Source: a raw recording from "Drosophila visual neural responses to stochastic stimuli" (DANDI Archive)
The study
The authors altered ion channel expression in single neuron types of the fly motion-detection circuit and imaged neurons by two-photon microscopy while living flies viewed visual stimuli. They asked how the timing of inputs to the direction-selective T4 and T5 cells sets the speed tuning of motion detection.

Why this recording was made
It is one of many, not chosen for what it shows, and may be uneventful. It shows Mi1 neurons, excitatory medulla inputs to T4, in the optic lobe of a female fly with a dominant-negative Shaker potassium channel in Mi1. GCaMP6f brightens as calcium rises. One grey panel. The 59.69 s clip (195 frames, about 0.31 s apart) comes from raw frames 7585-8364 of 10105, four averaged per frame, so faster changes are blurred. Times assume 13 Hz; the file's series header says 3 Hz, taken to be an error. Stimulus content and times, and scale, are not stored. Stripes or uniform flicker are probably stray stimulus light. Stored frames appear motion-corrected, so jumps and black margins can occur; nine raw frames were moved back. Contrast is fixed; bleaching is uncorrected; the view may be rotated or mirrored.

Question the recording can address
Does fluorescence of these Mi1 neurons change during the clip, and if so where and when?

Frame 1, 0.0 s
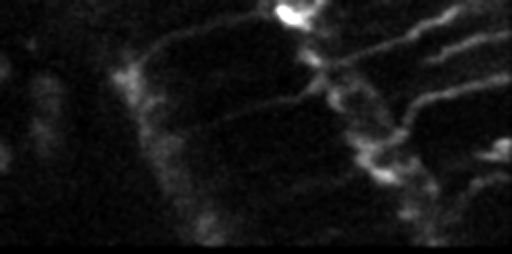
Mi1 neurons carry brightness-increase (ON) signals through the medulla. In other work, light hyperpolarises L1, so less of its inhibitory glutamate reaches Mi1 and Mi1 depolarises, although Mi1 keeps its ON responses when it alone loses the glutamate-gated chloride channel, so other inhibitory synapses must share the job (PMC6845231). Mi1 then excites T4 dendrites in layer M10 with acetylcholine, where its timing relative to other inputs helps set direction and speed tuning. Each Mi1 sends a fibre from its soma into a visual column and arborises mainly in M1, M5 and M9/10. Dominant-negative Shaker should weaken a fast, inactivating potassium current that helps repolarise the membrane, so Mi1 depolarisation, and the calcium it drives, could become larger or longer. This clip alone, without a control, cannot show that.

Here the Mi1 processes form a strongly fluorescent, looping arbor layer that receives thick neurites from one side. Thin axons connect it to a dimmer arbor band, with faint patches beyond. These are probably M1 with incoming cell-body fibres, then M5, then M9/10, though the oblique plane leaves this unconfirmed. Broken fibres probably leave the optical section rather than end.

The arbors are already visible, one intensely so, but brightness also reflects GCaMP6f expression, membrane density and focus. This frame therefore gives a starting level, not evidence of firing or of a light response; only changes over time can report calcium dynamics.

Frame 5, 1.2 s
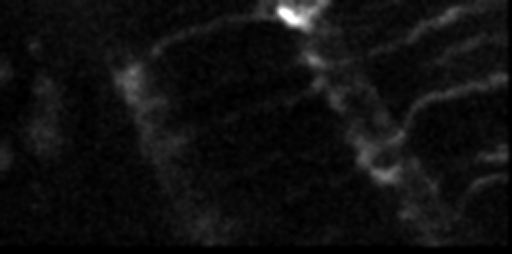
Most visible Mi1 compartments lose fluorescence together, which probably means that calcium is falling after a depolarisation that preceded the clip. The looping arbors, the next arbor band and the cell-body fibres drop mostly within the first 0.3 s, rebound slightly at 0.6 s, and then fluctuate at the lower level; the faint outer patches change less. GCaMP6f can decay that fast as calcium is buffered and pumped out.

The arbors and fibres keep their outlines as they dim, so little change of depth is needed. The one exception, a rounded profile beside a cell-body fibre, lies at the very edge of the field. It fades to a faint remnant as the brain shifts slightly sideways and crops it, so its loss says little about either depth or calcium. By 1.2 s the upper cell-body fibres have faded more than the arbors' own lower level would suggest, so the cells need not fall equally.

The brightest arbor stays near saturation, which may hide a decrease there. Apart from the small rebound no rise is seen, so this interval shows no clear light response.

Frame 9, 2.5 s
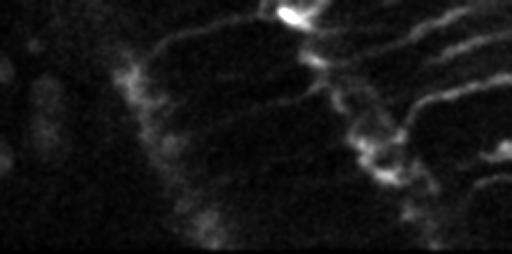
The Mi1 neurons probably undergo a shared rise in calcium here. Their fluorescence dips to its lowest at 1.5 s, then climbs in every step to 2.5 s in the looping arbors, the next arbor band and the cell-body fibres. The third and second fibres and the third fibre's loop about double or more, whereas the lowest arbors and the faint outer patches gain less.

A rise shared by several columns could follow a broad light increase: Mi1 depolarises in a graded way, voltage spreads through the cell, and voltage-gated channels admit calcium. Without stimulus times, spontaneous activity is equally possible, and the Shaker effect cannot be judged.

The loops and fibres keep their shapes while they brighten, which favours calcium over a new depth. The rounded profile beside one cell-body fibre also returns, from 1.5 s, but it lies at the edge of the field and comes back as the sideways shift reverses, so it is not a reliable guide to arbor calcium. The rise therefore shows that the cells have not simply settled after an earlier response.

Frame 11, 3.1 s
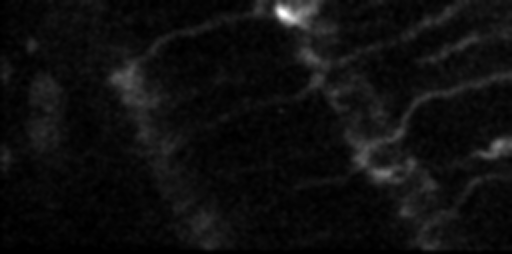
The Mi1 neurons probably lose calcium again, ending the brief rise at 2.5 s. The arbors dim in two steps, at 2.8 s and again by 3.1 s, with the looping arbors falling most, the next band following and the outer patches least; the saturated part of the brightest arbor shrinks too. Repolarisation closing calcium channels, with buffers and pumps clearing calcium, would fit.

The third cell-body fibre dims by about half yet stays joined to its arbor loop, as it already was at 2.5 s, and the loops keep their form. Loss of focus would not readily lower the signal so widely while sparing the outlines. A slight shift does accompany the fall, because the lowest fibre can be followed farther toward the arbors and a thin axon on the loop's far side becomes clearer, neither of which falling calcium would do.

The continuity of fibre and loop supports reading the looping layer as the first arbor that incoming fibres reach, probably M1. Rise and fall together make a calcium transient the simpler account.

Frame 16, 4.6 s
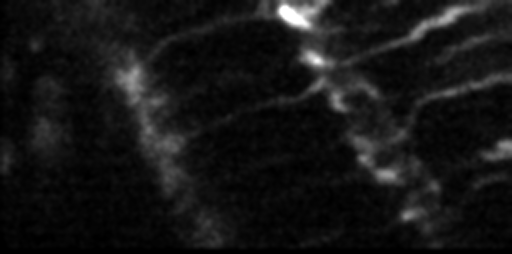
The Mi1 neurons probably undergo another calcium rise after a deeper low, and this one is uneven between columns. Between 3.1 and 3.7 s the arbors and cell-body fibres dim progressively while their outlines persist, and they are still low at 4.0 s. By 4.3 s the looping arbors and the next band brighten abruptly, and they brighten further by 4.6 s.

The uppermost cell-body fibre, the hooked arbor it feeds and the middle of the next band gain most and pass their levels at 2.5 s; the middle axon between them brightens as well. The third fibre's loop recovers less and stays below its 2.5 s level, and the lowest arbors hardly change. Because fibre, arbor, axon and deeper arbor follow one another along a column, graded depolarisation of one Mi1 cell on top of a weaker shared rise fits well, whether driven by light or spontaneous. The outer patches gain modestly and the background stays dark, which argues against stray light.

Some movement remains possible, since the lowest fibre loses its visible link to the arbors. The rise cannot measure the Shaker effect.

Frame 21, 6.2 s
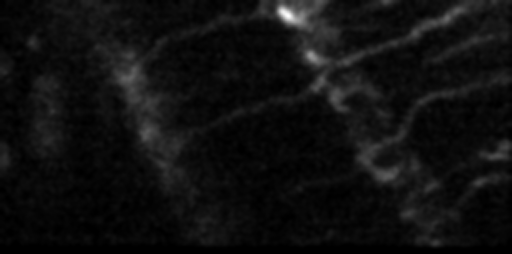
The Mi1 neurons probably end this interval with lower calcium, after a raised level that lasted about a second with one interruption. The first arbor layer, the next band and the cell-body fibres stay bright to 4.9 s, dip at 5.2 s, recover by 5.5 s, then dim in two steps to 6.2 s. The dip is a weak sign of signalling, because the loops also blur and a fibre's link to its loop fades, as brief movement would cause.

The final fall is better evidence. At 4.9 and 6.2 s similar anatomy is in view, including the lowest cell-body fibre curving toward the arbors and a faint axon beyond them, yet the arbors are much dimmer at 6.2 s. Depth alone explains that less well than repolarisation, with channels closing and calcium being cleared. The outer patches fade only modestly.

The lowest fibre's lost link at 4.6 s was therefore a matter of focus. Whether the fall follows a stimulus, or is shaped by the Shaker change, remains unknown.

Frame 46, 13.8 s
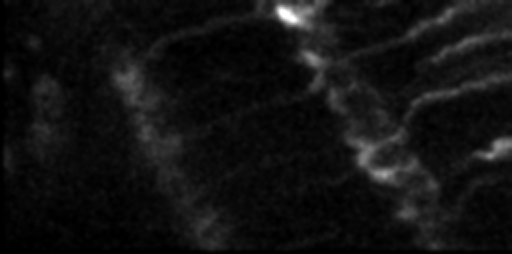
The Mi1 neurons probably continue to have calcium rises and falls lasting from a few tenths of a second to about a second, partly shared and partly differing between columns. The first arbors are low at 7.4 s and strongly raised at 8.6 s, when the loops have nearly the same hooked outline as at 6.2 s yet are much brighter. The lowest cell-body fibre and its arbor peak slightly later, at 9.2 s, reaching their brightest while the hooked arbor is already lower. All are low again by 10.2 s.

A second shared rise follows at 10.8 s, strongest in the uppermost column, and the third fibre's loop peaks at 11.7 s. A low at 12.3 s gives way to a moderate rise at 13.8 s. Repeated graded depolarisation that reaches neighbouring columns at slightly different times would fit, whether visually driven or spontaneous.

By 13.8 s the second cell-body fibre is brighter than at 6.2 s while the lowest fibre is dimmer. The fibres otherwise keep their shapes, so different calcium levels in different cells explain this as well as a shift in depth does. Neither a regular rhythm nor a Shaker effect can be inferred from these cycles.

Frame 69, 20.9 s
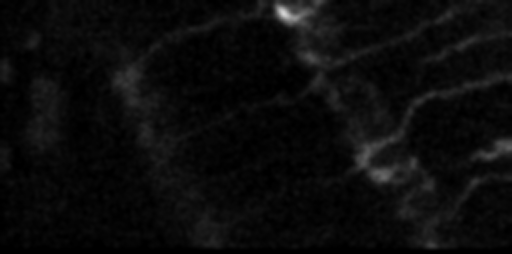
Neighbouring Mi1 neurons probably become active one after another here, before a shared fall in calcium. From 14.2 to 15.1 s the uppermost cell-body fibre and the hooked arbor it feeds more than double, and the middle of the next band brightens, while the third fibre and its loop sink to about their level in the low at 3.7 s. The fourth and lowest fibres keep their shapes, so the third column is more likely at rest than out of the section.

From 15.7 s a lower arbor loop brightens, and by 17.5 s it has more than tripled from its 15.1 s level, together with the axon segment leaving it and the fourth fibre. The third fibre and its loop rise next, and peak with the lowest and fourth fibres at 19.4 to 19.7 s. A stimulus crossing the visual field could recruit columns in such an order, but so could unrelated activity in separate cells.

By 20.9 s these columns are all much dimmer, although the third fibre still joins its loop and the thin connecting axons stay clear. Repolarisation and calcium clearance would fit. Neither a visual trigger nor a Shaker effect can be identified.

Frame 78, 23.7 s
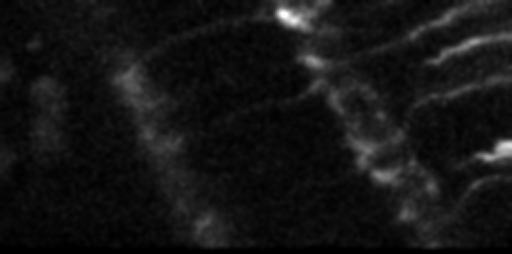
The Mi1 neurons stay in a low-calcium state for about 2.5 s, then probably undergo an abrupt shared rise. The first arbors dim further, with a small rebound in some arbors at 21.8 s, and are at their faintest around 22.2 to 22.8 s. They begin to recover by 23.4 s and brighten sharply by 23.7 s, together with the next arbor band and several cell-body fibres, while the outer patches barely change.

The last step is the stronger evidence: the oval loop, the bend of the third fibre and the free end of the second keep nearly the same outline from 23.4 to 23.7 s, so little depth change is needed. Graded depolarisation opening calcium channels in several columns at once would fit, and no trigger can be identified.

The earlier dimming is less clear. The third fibre's link to its loop fades by 22.8 s and stays weak at 23.7 s even as its outer part brightens, so it has probably partly left the section.

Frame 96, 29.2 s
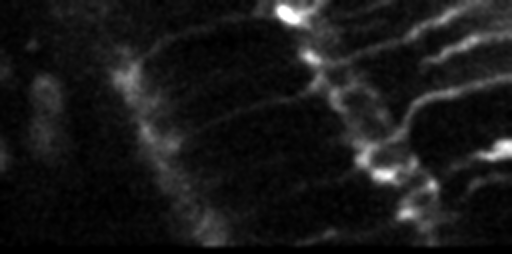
The Mi1 neurons go through two more probable calcium rises, in overlapping sets of columns. By 24.6 s the third and fourth cell-body fibres and the lower loops have dimmed from 23.7 s, but the uppermost fibre and the hooked arbor it feeds hold up or brighten, so the columns part company. A small brain shift at 24.6 to 25.2 s contributes, yet the hooked arbor keeps its form.

A strong rise follows at 26.2 to 26.8 s. The uppermost fibre, hooked arbor and middle of the next band become as bright as, or brighter than, at any other time in this interval, and the third fibre regains its link to its loop as both brighten. The lowest column stays dim.

After a low at 28.0 s, the lower loop recovers first, and between 28.3 and 29.2 s the lower loops, the second to fourth fibres and the next band all brighten strongly with similar outlines. An axon segment beyond the lower loop brightens with it, as one cell's calcium would. The outer patches rise too, by about half, which suggests that the deeper Mi1 processes join in. Graded depolarisation of several columns would fit; no trigger can be identified.

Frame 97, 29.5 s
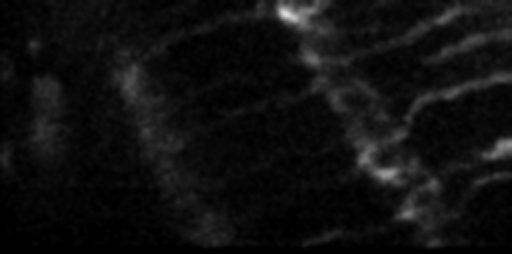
The Mi1 neurons probably undergo a rapid shared fall in calcium, ending the rise seen at 29.2 s. Within one 0.3 s step the first arbors, the next band and the upper four cell-body fibres all dim strongly. The outer patches lose about a fifth, which suggests that the deeper processes follow weakly. The third fibre keeps its bend, the fourth its stepped outline and the lower loops their shape, so loss of focus alone is an unlikely cause. Repolarisation closing calcium channels, with buffers and pumps clearing calcium, would fit, and GCaMP6f can report much of such a fall this quickly.

The lowest fibre dims least, and looks sharper and more continuous as the others fade. Together with slight blurring of the first arbors this points to a little movement, which could exaggerate the drop. The brief peak therefore cannot show how disrupting Shaker affects response duration, and no trigger can be identified.

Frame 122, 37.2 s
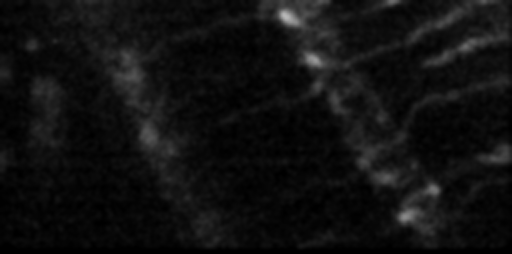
The Mi1 neurons probably go through a rebound, a broad calcium rise and a long low, after which one column recovers ahead of the rest. Following a brief rebound at 29.8 s, the arbors are low at 30.5 to 30.8 s, flicker up at 31.1 s, and rise from 32.0 s to a shared peak at 32.9 to 33.5 s. The second and third cell-body fibres brighten most, but the hooked arbor, the uppermost fibre and the next band peak in the same half-second.

By 34.8 s the third fibre still joins its loop, yet both are much dimmer, as are the next band and the other upper fibres. Repolarisation followed by calcium clearance would fit, although a small brain shift accompanies the change. The outer patches fall less. The cells then stay low to about 36 s.

From 36.3 s the lower loop brightens steadily, and the axon segment beyond it follows, while the third fibre and loop stay near their minimum. Two parts of one column rising together favours calcium in that cell over a change of depth. No trigger or Shaker effect can be identified.

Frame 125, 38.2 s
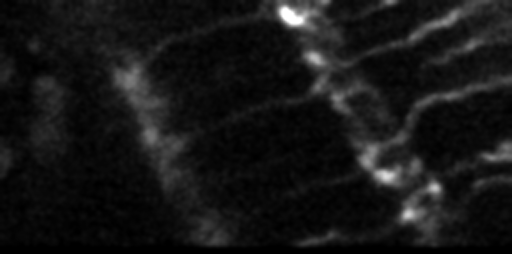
The Mi1 neurons probably undergo another calcium rise that begins in one column and becomes shared. The lower loop, already recovering at 37.2 s, leads: it reaches its peak at 37.8 s, and the axon segment running on from it more than doubles over the same steps. The third fibre and its loop, the uppermost fibre, the hooked arbor and the next band follow and are brightest at 38.2 s, while the outer patches gain only slightly.

The last step is strong evidence for calcium: the third fibre keeps its bend and its loop keeps its outline while both brighten. Graded depolarisation admitting calcium in several columns would fit, with the lower-loop cell activated a few tenths of a second earlier, but no trigger can be identified.

A change of depth is not needed to explain the order, because neighbouring fibres keep their shapes. The second fibre dims slightly at the end, as cells with different inputs may. Thin axons beyond the first arbors become more continuous, two of them nearly reaching the next band, which supports the reading of columnar Mi1 axons linking successive layers.

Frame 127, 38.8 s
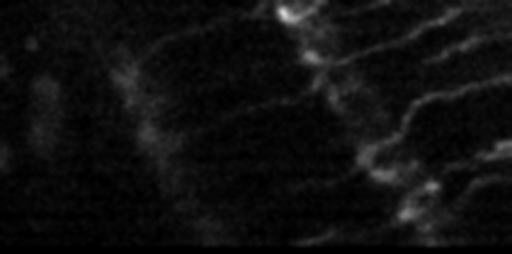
The Mi1 neurons probably undergo another shared fall in calcium, so the rise seen at 38.2 s did not last. The first arbors, the next band and most cell-body fibres dim modestly by 38.5 s and more strongly by 38.8 s, while the outer patches fall by less, roughly a quarter. The lower loop and the axon segment beyond it, which had led the rise, fall along with the other columns. The third fibre still follows its bend into its loop, whose lower rim and neighbouring loop keep their outlines as they dim. Loss of focus alone would not readily do this; repolarisation closing calcium channels, with calcium then being buffered and pumped out, fits better.

Any depth change is small. The oval loop above the third fibre's junction nearly dissolves, whereas the uppermost fibre looks thinner and sharper, but the other fibres and the connecting axons stay traceable. The size of the fall is still only approximate. Neither a trigger nor a Shaker effect on this decay can be identified.

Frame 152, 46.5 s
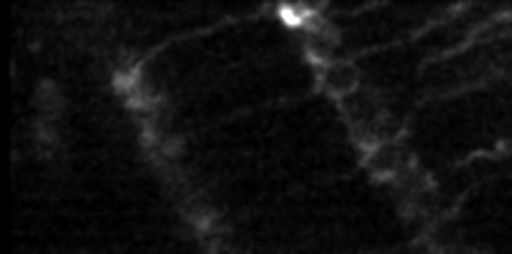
The Mi1 neurons probably undergo further calcium rises, at 40.0 and briefly at 42.8 s, before a lasting shift of the brain from about 43.4 s obscures activity. At 40.0 s the lower first arbors, the third and fourth cell-body fibres and the top of the next band brighten with outlines similar to those at 38.8 s, which fits graded depolarisation admitting calcium. By 42.5 s the third fibre still reaches its loop, yet both are much dimmer, as repolarisation and calcium clearance would predict. At 42.8 s the fibres, first arbors and next band brighten together for a few tenths of a second.

As the brain shifts, the fourth and lowest fibres change shape, which calcium cannot cause. The third fibre fades by 44.3 s and its loop by 44.6 s, so their decline mixes a possible calcium fall with a change of section. The uppermost column holds its form, however, and its hooked arbor, the nearby first arbor and the middle of the next band are raised at 44.0 to 45.2 s, which is weak evidence for activity there. By 46.5 s a ring-shaped profile sits beside the upper arbors and the lowest fibre reaches the lower arbors. No trigger or Shaker effect can be identified.

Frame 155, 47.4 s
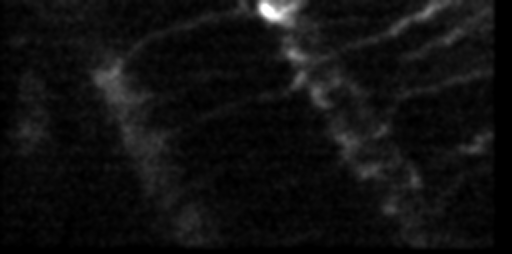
The fly's brain probably moves abruptly here, so these frames give little reliable information about Mi1 calcium. The first arbors and cell-body fibres dim and lose definition at 46.8 s, smear at 47.1 s, and are sharp again by 47.4 s, displaced and with different parts in view. Falling calcium would dim these processes but not smear their outlines; movement within the averaged frames would, perhaps from muscle contraction or a struggle by the fly.

The anatomy suggests that the brain is moving back toward its earlier depth. By 47.4 s the ring-shaped profile below the uppermost fibre has given way to the hooked arc seen before the shift, the uppermost and third fibres are clearer, and the fourth fibre again looks like a compact patch. The lowest fibre has not yet returned, and the middle axon again links the first arbors to the next band.

The first arbors brighten in the last step and the next band follows to a smaller degree, but both are also recovering from the smear, so this is weak evidence for a calcium rise. The third fibre's return supports part of its earlier fading being a matter of focus.

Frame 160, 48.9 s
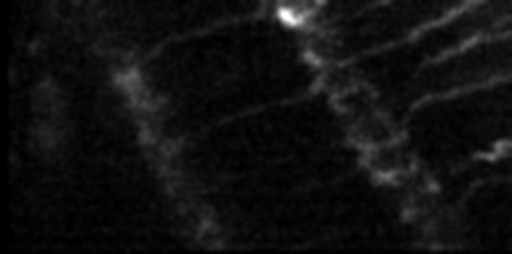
The Mi1 neurons probably end this interval with another shared calcium rise, after more than a second at a lower level. The first arbors, the next band and the cell-body fibres dim by 47.7 s, so the possible rise at 47.4 s did not last. The first arbors recover only slightly at 48.0 s and are faint again by 48.6 s.

All three then brighten by 48.9 s, while the outer patches stay level. The third fibre's bend and the loop rim below it keep nearly the same course during this step, which favours graded depolarisation admitting calcium over refocusing alone.

The brain is settling back, however. The third fibre's link to its loop returns by 48.0 s while the arbors remain fairly dim, which supports focus having contributed to its loss, and by 48.9 s the fourth and lowest fibres have nearly regained the shapes they had before the shift. Some sharpening of the middle axon and of an arbor loop may therefore inflate the rise. No trigger or Shaker effect can be identified.

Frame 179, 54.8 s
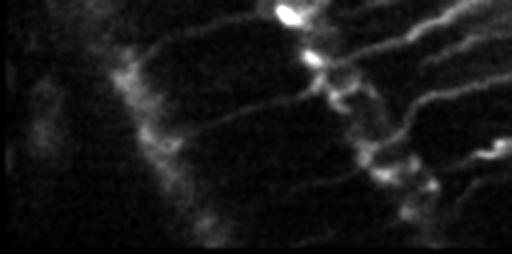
The Mi1 neurons probably spend about four seconds at mostly low calcium, interrupted by small rises, then undergo one of the clip's strongest rises. The first arbors, the next band and the cell-body fibres dim by 50.2 s, brighten briefly at 51.4 s to at least their 48.9 s level, and partly again at 53.2 s. They are low at 53.8 to 54.2 s, brighten sharply at 54.5 s and peak at 54.8 s. Because the signal recovers well beyond its 48.9 s level, bleaching cannot explain the low.

The third fibre joins its loop at both 49.8 and 54.8 s, yet both are much brighter later, so depth is not the main cause. The uppermost fibre, the hooked arbor, the middle axon and the next band gain most, the third and fourth fibres and lower loops less, and the lowest fibre and its arbor hardly at all. Graded depolarisation that admits calcium along whole cells, from cell-body fibre to axon, but to different extents in different columns, would fit.

The outer patches rise by about a third, mainly the one nearest the lower end of that layer, so the deeper processes may take part. No trigger or Shaker effect can be identified.

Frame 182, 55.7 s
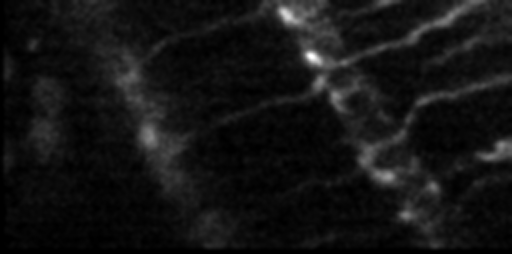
The Mi1 neurons probably begin to lose calcium after the strong rise at 54.8 s, but the fall is only partial by the end of this interval. The first arbors, the next band and most cell-body fibres dim slightly by 55.1 s, hold or recover a little at 55.4 s, then dim more clearly by 55.7 s. The uppermost fibre and its hooked arbor have lost about a third, yet stay far above their level before the rise, and the outer patches dim little. The third fibre keeps its bend and its junction with the loop as both fade, and the middle axon stays traceable. Partial repolarisation with calcium clearance fits this better than loss of focus.

A compact spot in the next band stays bright as its surroundings fade. A bright knot in the first arbors holds up in the same way, and the two rise and fall together elsewhere in the clip, so they are probably two arbors of one Mi1 cell whose calcium falls more slowly than its neighbours'.

Slight depth change cannot be excluded, since the hooked arbor loses its side branch in the last step. The pause could be renewed weak depolarisation, and this decay cannot reveal the Shaker effect.

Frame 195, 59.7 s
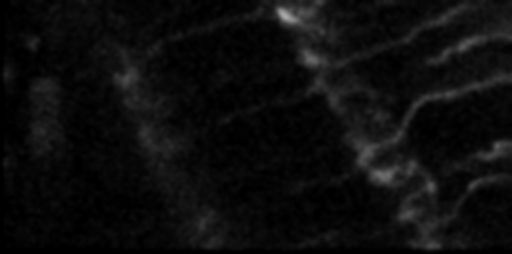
The Mi1 neurons probably renew their rise at 56.0 s, fall to a moderate level, and rise twice more before ending low. At 56.0 s the first arbors, the next band and most cell-body fibres, including the second and lowest, brighten again. They dim by 56.9 s, brighten by 57.8 s with a smaller gain in the next band, and are lower at 59.1 s. The third fibre joins its loop throughout, and both dim from 57.8 to 59.1 s without losing that junction, which fits repolarisation and calcium clearance better than loss of focus.

A last brief rise at 59.4 s lifts the second and fourth fibres, the lower loops and the next band, and by 59.7 s most of these are dim again. The lowest fibre hardly changes in those steps, so it stands out because the other columns have fallen. The fibres keep their shapes, so a shift in depth is not needed.

Across the clip, Mi1 fluorescence therefore changes repeatedly, partly together and partly column by column, in the first arbors, cell-body fibres, axons and next band, and weakly in the outer patches. Calcium signals are likely; their trigger and any Shaker effect remain unresolved.

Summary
Mi1 neurons carry ON signals down medulla columns. In other work, light relieves inhibition from L1, through glutamate together with other inhibitory synapses (PMC6845231); Mi1 depolarises in a graded way, calcium enters, and acetylcholine is released onto T4. Dominant-negative Shaker should weaken a repolarising potassium current.

Here, cell-body fibres enter a looping first arbor layer (probably M1), and thin axons link it to a next band (probably M5). Fainter patches lie beyond, perhaps M9/10. Broad calcium rises are probable near 2.5, 4.6-5.5, 8.6, 10.8, 19.5, 23.7, 26.8, 29.2, 33, 38.2, 40.0, 42.8, 54.8-56.0 and 57.8 s. Low periods include 3.7, 10.2, 21-23, 35-36 s and most of 50-54 s. Single columns also act alone: the uppermost near 15 s, the lower-loop column near 17.5 s and from 36.3 s. In these, fibre, arbor and axon brighten together.

Brain movement is small for most of the clip. It clearly changes the section from about 43.4 s, smears the tissue at 47.1 s, and has largely reversed by 48.9 s.

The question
Yes for where and when; no for why. Mi1 fluorescence changes repeatedly. Roughly 60% of the variation across six columns is shared; the rest follows columns. The uppermost fibre correlates 0.96 with its own arbor and 0.76 with its axon, but 0.62 with the third fibre and 0.20 with the lowest. The outer patches follow with smaller amplitude. Fibre shapes hold through most changes, including 14-20 s and the end of the clip, so calcium is the likelier cause. A depth shift that happens to favour one column cannot be fully excluded, and activity at 43.4-48 s cannot be judged. Without stimulus times, the movie cannot show the trigger or any Shaker effect.

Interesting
1. Neighbouring Mi1 cells share part of their activity yet can be active separately, as expected of columnar neurons with small receptive fields. Confidence is moderate: another clip from this fly and one from a control fly also show column-specific signals, so this need not reflect Shaker. A calcium-insensitive red marker and small spots of light would test it.

2. Cell-body fibres brighten with their arbors and axons, as at 29.2 and 54.8 s. Depolarisation may spread through the whole cell and open calcium channels outside the synaptic layers. I am fairly confident of the shared change, less so of the mechanism. Voltage and calcium imaging in single labelled cells, with calcium-channel knockdown, could test it.

3. Some columns, mainly the lowest, tend to rise about every 10 s (near 9, 19, 29 and 38 s). The rhythm is weak here and not significant in most regions, but a similar period dominates the other clip from this fly and part of the control clip, so a repeating visual stimulus is a plausible driver. Confidence is low to moderate. Logged stimuli and imaging in darkness would settle it.

